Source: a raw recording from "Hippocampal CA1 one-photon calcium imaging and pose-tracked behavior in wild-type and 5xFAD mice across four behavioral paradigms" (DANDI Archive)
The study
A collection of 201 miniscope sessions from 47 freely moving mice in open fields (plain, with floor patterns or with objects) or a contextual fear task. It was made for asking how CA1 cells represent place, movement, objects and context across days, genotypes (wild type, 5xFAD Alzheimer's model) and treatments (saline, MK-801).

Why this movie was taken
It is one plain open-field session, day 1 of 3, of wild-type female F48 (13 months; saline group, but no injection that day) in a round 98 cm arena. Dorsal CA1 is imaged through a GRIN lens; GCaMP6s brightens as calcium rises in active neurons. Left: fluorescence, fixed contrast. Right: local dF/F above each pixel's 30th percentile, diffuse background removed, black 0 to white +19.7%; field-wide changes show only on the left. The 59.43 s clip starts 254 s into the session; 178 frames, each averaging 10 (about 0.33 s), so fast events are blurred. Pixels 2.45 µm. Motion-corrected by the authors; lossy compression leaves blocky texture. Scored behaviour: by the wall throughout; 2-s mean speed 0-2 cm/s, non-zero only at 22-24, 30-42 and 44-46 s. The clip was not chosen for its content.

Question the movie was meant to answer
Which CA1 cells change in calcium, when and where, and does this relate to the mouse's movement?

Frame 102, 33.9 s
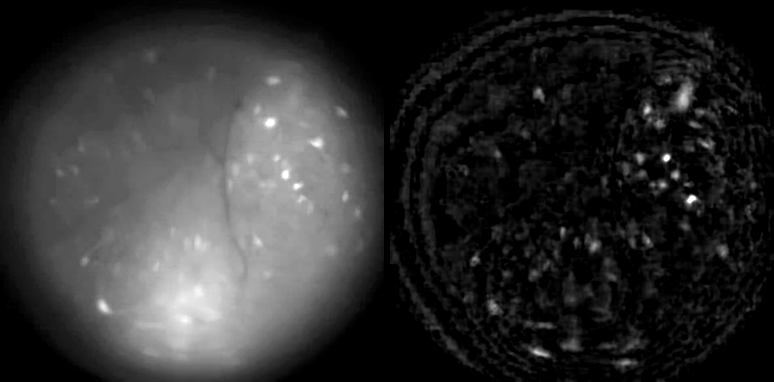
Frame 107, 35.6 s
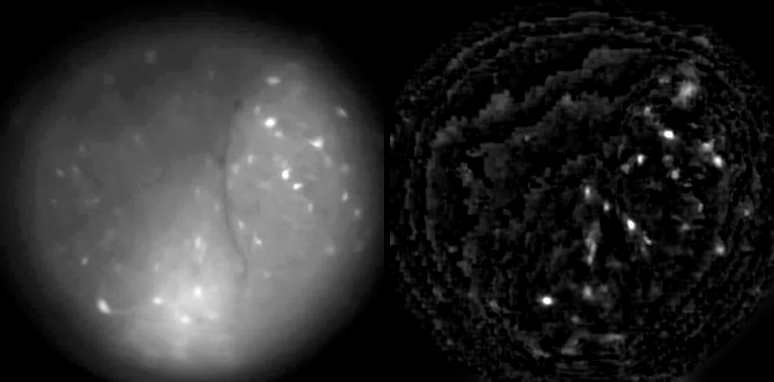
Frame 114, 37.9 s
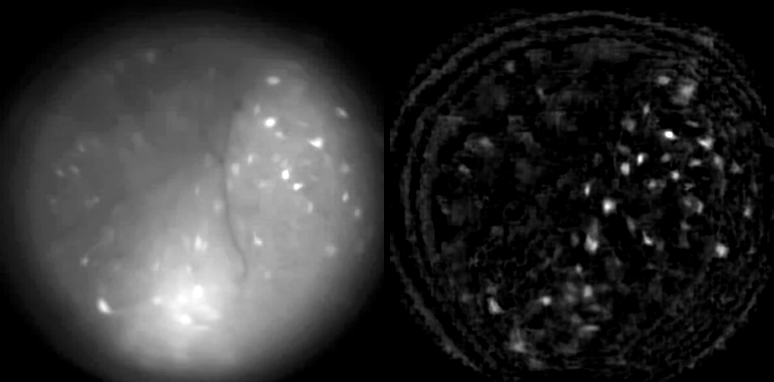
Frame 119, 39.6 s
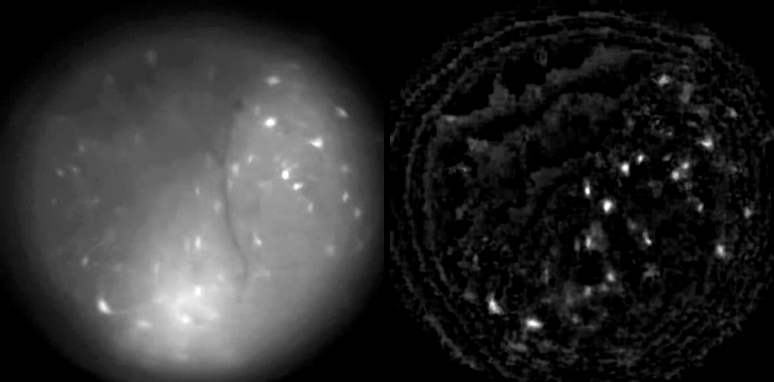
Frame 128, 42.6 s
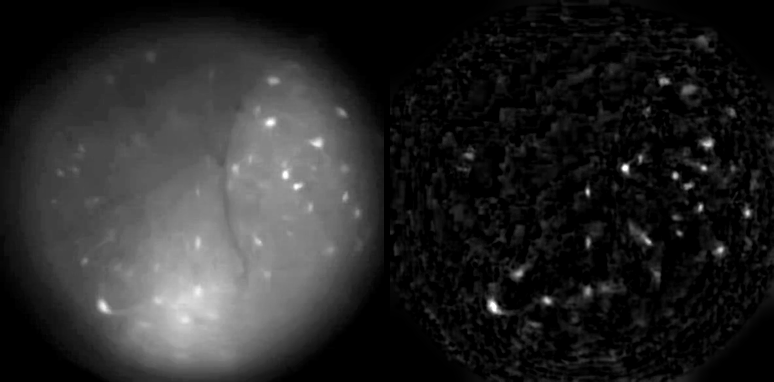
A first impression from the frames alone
Two cells stay raised for about 20 s or more across movement and immobility, and one had earlier cleared its calcium in a few seconds. Both somata rise between about 33.6 and 40 s and stay strong to the end, 13 s after the last scored movement. The vessel-side site was also bright at 0.0 s, dim at 1.7 s and barely visible at 3.4 s, so calcium there can clear within seconds. This weakens slow indicator clearance as the cause for that cell and favours renewed spiking or another sustained calcium source. Place-related or state-related firing at the new resting spot, an interneuron, or a non-neuronal cell (the CAG promoter is not neuron-specific) are all possible. A lasting focus change remains possible, but the two start at different times and hold through haze falls.

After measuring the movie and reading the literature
Ten hippocampal spots stay bright after small movements
In one clip, ten bright spots in a mouse's hippocampus brightened around a bout of small movements and stayed bright for at least 13 seconds after the last scored movement, and for one cell this clearly outlasts the rate at which it had faded earlier.

The movement cause is not established, and that comes first. The rise accompanies one small movement bout (30-42 s). In the same mouse's fear test, with the cells re-identified, 10 of 14 seem to follow recent motion, better than in any of 29 time shifts; but once slow trends are removed only 3 of 14 do, and neither named cell is among them. The tailed cell also rises a little at 15-20 s with scored speed zero.

What is seen is solid. Both named cells brighten and are still bright at the end, 13 s after the last scored movement, in every late frame. Removing haze leaves 31 and 28 units against earlier noise of 4.4 and 2.9. There is no image shift; vessel contrast dips slightly in the movement bout but recovers while the cells stay up, and 26 other bright spots stay flat. They are not alone: 22 of 145 spots step up and none down, against 2-5 up and 1-5 down in earlier windows, and 10 hold in every late frame.

Two details of the first reading fail. The vessel-side cell had not dimmed by 1.7 s and was far from gone at 3.4 s; it fell with a time constant of 3.5 s, reaching its floor after about 6-7 s. And the two cells' half-rises differ by under a second.

Its main inference holds for that cell. Draining at the earlier rate would leave 1-2 units at the end; 34 remain. Continued firing or another continuing calcium source is likely, unless clearance slows at higher load. For the tailed cell it is about even: its earlier fall predicts 12-15 units against 34, but its 38 s fade in the fear test predicts about 29. Of the other eight sustained spots, four never fell earlier, three fits are unconstrained and one is partly saturated. Thus continued activity is clear in 1 of 10, suggestive in 1 and undecided in 8.

Spiking, cell type, position and arousal are untested. Averaging cannot make a 13 s plateau but hides whether it is bursts or steady firing; the clip's end makes durations lower bounds.

Signals of 13 s or more occur in all five other movies, so long signals are ordinary here; the rise-then-hold pattern was not tested in the other mice. The dataset record says nothing on this. The nearest paper opened, on persistent interneuron barrage firing (PMC3952511), shows activity outlasting its trigger by tens of seconds. What is left is a spontaneous example of similar duration, in unidentified cells of one moving mouse: a new case of a known kind, of modest interest.

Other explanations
1. Slow indicator or calcium clearance, including overfilled bright cells: about 20% for B, 45% for A, open for the other 8. For: long-signal spots have a high baseline (median 27 against 3); A's smooth fear-test fade (tau 38 s, R2 0.987). Against: faster earlier falls of B and A. The 38 s fade may instead be declining firing, with some bleaching (field 123 to 113).
2. What sustains the activity if it is real, not ranked further: place or head direction at the new resting spot, arousal or unscored head movement, intrinsic persistent firing. Place: no position trace, so untested; B is also tonic for 47 s in another chamber, weakly against. Movement/arousal: rise accompanies the main bout, but the trend-removed fear-test result is against it, and A rises by 4.4 units from 10-15 to 15-20 s with scored speed zero.
3. Lasting focus or tissue change: about 5%. For: one component explains 76% of variance in 14 chosen risers, steps are all upward, and vessel contrast dips transiently during movement. Against: vessel recovers while the cells stay up, 26 flat bright spots, no lateral shift, spread of half-rise times about 31-41 s across the group.
4. Non-neuronal cells: about 5%, not tested.
5. Haze leakage: <3%.

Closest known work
NEAREST: PMC3952511 (opened): persistent barrage firing in interneurons outlasts its trigger by tens of seconds (CA1 neurogliaform cells in slices about 48 s; neocortical ones in anaesthetised mice about 36 s). Same: activity outlasting drive by tens of seconds. Differs: induced by hundreds of evoked spikes, electrical recording, identified cells, no behaviour. Left as new here: only a spontaneous example of comparable duration in unidentified CA1 cells of a freely moving mouse, without spikes.
PMC6428725 (opened): calcium in identified CA1 oriens/alveus interneurons in running and immobility; head-fixed, dendrites; passages read show no ~20 s holding.
PMC6861217 (opened): OLM-cell plateau potentials outlasting stimulation by seconds; slices, shorter.
PMC13400744 (opened): place cells coding location and arousal in immobility; electrodes, head-fixed.
PMC11501041 (opened): CA1 interneuron networks and synchrony at rest; duration not the question.
PMC12405281 (opened): miniscope CA1/alveus in 5xFAD fear conditioning; population rates.
PMC11265795 (not opened; title and abstract opening): aberrant calcium microwaves after viral indicator expression under synapsin; waves, not fixed somata.

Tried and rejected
Rejected: image shift, lasting focus change, haze leakage and saturation as causes for A and B; dimming by 1.7-3.4 s; different start times of A and B; movement-following as a shown cause.
Against my own first reading: 12 fully sustained spots was a miscount (10); the fear-test count of 11 of 14 rested on rounded, trended correlations (10 of 14; 3 of 14 after detrending); cell (242,198) goes opposite to motion there (-0.63), and (174,285) too. Null windows also produce 2-5 steps.
Limits: (174,285) saturated 29.5%, (186,296) 10.4%; (122,270) moves opposite to haze, so annulus subtraction can mislead. Spot half-decay statistics (median 1.3 s) were not used because many peaks are small ripples. A check failed on syntax and was rerun as a check.
Data processing: 10-frame (0.33 s) averaging can merge repeated short bursts into a smooth plateau but cannot make a >13 s rise; it hides whether it is bursts or steady firing. One-photon projection may mix overlapping cells. Plateaus were measured on the left panel, so the right panel's 30th-percentile baseline does not create them. The excerpt cuts off both the start of the early elevation and the end of the plateau, so durations are lower bounds. Speeds are rounded 2-s means; small head movement is invisible.

